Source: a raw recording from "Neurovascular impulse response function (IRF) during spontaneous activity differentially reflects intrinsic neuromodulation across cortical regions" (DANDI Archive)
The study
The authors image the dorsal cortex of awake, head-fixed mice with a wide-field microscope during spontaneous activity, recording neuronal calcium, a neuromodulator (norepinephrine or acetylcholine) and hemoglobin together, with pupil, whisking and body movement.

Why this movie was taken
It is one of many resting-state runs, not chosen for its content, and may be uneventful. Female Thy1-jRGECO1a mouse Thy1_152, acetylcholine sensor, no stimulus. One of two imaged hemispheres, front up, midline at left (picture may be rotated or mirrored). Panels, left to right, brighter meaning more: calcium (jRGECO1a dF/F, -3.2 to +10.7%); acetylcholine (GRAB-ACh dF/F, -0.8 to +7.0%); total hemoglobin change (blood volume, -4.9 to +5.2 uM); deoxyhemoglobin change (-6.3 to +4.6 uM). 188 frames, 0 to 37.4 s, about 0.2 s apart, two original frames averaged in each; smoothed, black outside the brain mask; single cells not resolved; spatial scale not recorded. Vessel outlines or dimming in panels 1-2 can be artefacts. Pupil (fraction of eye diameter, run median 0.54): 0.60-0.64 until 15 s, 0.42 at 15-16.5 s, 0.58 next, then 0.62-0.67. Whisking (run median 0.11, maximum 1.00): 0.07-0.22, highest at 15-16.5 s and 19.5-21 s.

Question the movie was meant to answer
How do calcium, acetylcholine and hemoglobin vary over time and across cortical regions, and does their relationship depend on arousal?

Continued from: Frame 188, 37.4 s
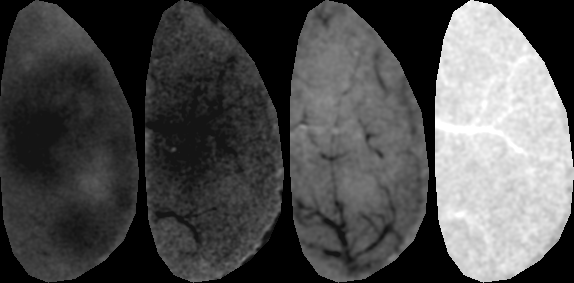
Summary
Pyramidal activity, cholinergic input and blood supply interact in this cortex, but they change on different spatial scales. Pyramidal networks switch regionally within fractions of a second: lateral cortex stays active while medial-central cortex is quiet at 7.8 s, and medial-central cortex bursts at 10.2, 13.2, 17.4, 19.0-20.2, 21.0, 25.8 and 28.8-32.6 s, often followed by lulls. After most bursts blood volume rises about 0.8 s later, almost hemisphere-wide after the early ones (11.0, 13.8 s) and mostly over the same territory after later ones (19.6-20.6, 21.8-22.0, 26.6, 29.4-32.2 s). Deoxyhemoglobin then clears, as expected if neuronal signals relax arterioles.

Oxygen balance also swings across the whole hemisphere every few seconds. Deoxyhemoglobin often rises while neurons quieten, so weaker delivery is more likely than greater use. Veins swing further than tissue and only briefly lag it. GRAB-ACh mirrors deoxyhemoglobin, but also rises with calcium bursts. The deficit is deepest at 4.4 s and nearly as deep at 37.4 s, when medial-central calcium and GRAB-ACh are very low.

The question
The movie answers this partly. Calcium varies fastest and most regionally; blood volume combines local responses with wider swings, and deoxyhemoglobin is the most uniform. In medial-central cortex calcium leads blood volume by about 0.8 s and the fall of deoxyhemoglobin by about 1 s. Acetylcholine is only partly readable: vein contrast in GRAB-ACh reverses with deoxyhemoglobin (dark at 0.0 s, bright at 22.0 s), showing residual hemoglobin influence, yet medial GRAB-ACh jumps with bursts at 13.2, 25.6 and 28.8 s by more than deoxyhemoglobin can explain.

For arousal, the pupil says little because it stays wide except at 15-16.5 s, a possible tracking error. Whisking says more. In its six highest periods (15-18, 19.5-21 and 28.5-33 s) medial-central calcium averages about 6.6%, against 1.0% otherwise, with GRAB-ACh high and deoxyhemoglobin usually low; the end combines the lowest whisking with the lowest average calcium. Calcium also predicts medial blood volume better after 15 s than before. This suggests state dependence, but rests on two episodes in one clip, and weaker early bursts would themselves make coupling harder to see.

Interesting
1. Medial-central bursts reuse a territory with a sharp lateral border (21.0, 29.0 s), and the two long episodes coincide with whisking. It could be one strongly connected sensorimotor network. I am fairly sure of the recurrence, less of its identity or of movement as the cause, since bursts at 10.2 and 13.2 s come with less whisking. Atlas registration, finely timed whisker tracking and local silencing would test it.

2. Deoxyhemoglobin swings hemisphere-wide, irregularly, and in the first 15 s is only partly predicted by calcium (4.4, 8.8 s). Blood pressure, breathing or coordinated vessel tone could add to neuronal drive. Recording pressure, respiration and flow, and imaging both hemispheres, would separate these.

3. The posterior tree empties abruptly as bursts begin (18.8, 25.8, 28.8 s), before cortical arteries fill. It may be a meningeal or draining vessel, which in other work loses blood at movement onset [PMC11931294]. My confidence is moderate at best, because brain motion also occurs around then and the missing deoxyhemoglobin outline would also fit an artery. Depth-resolved imaging would identify it.

4. At 28.8 s medial GRAB-ACh rises from 1.2 to 2.9% with the calcium burst while deoxyhemoglobin falls less than 1 uM, and at 37.4 s it is lowest in silent medial-central cortex. Acetylcholine may follow local network state. Leakage of jRGECO1a into the GRAB channel, reported as 3-9% in a similar system [PMC11177117], seems too small, but correction error remains possible. A ligand-insensitive GRAB sensor and cholinergic axon imaging would test this.

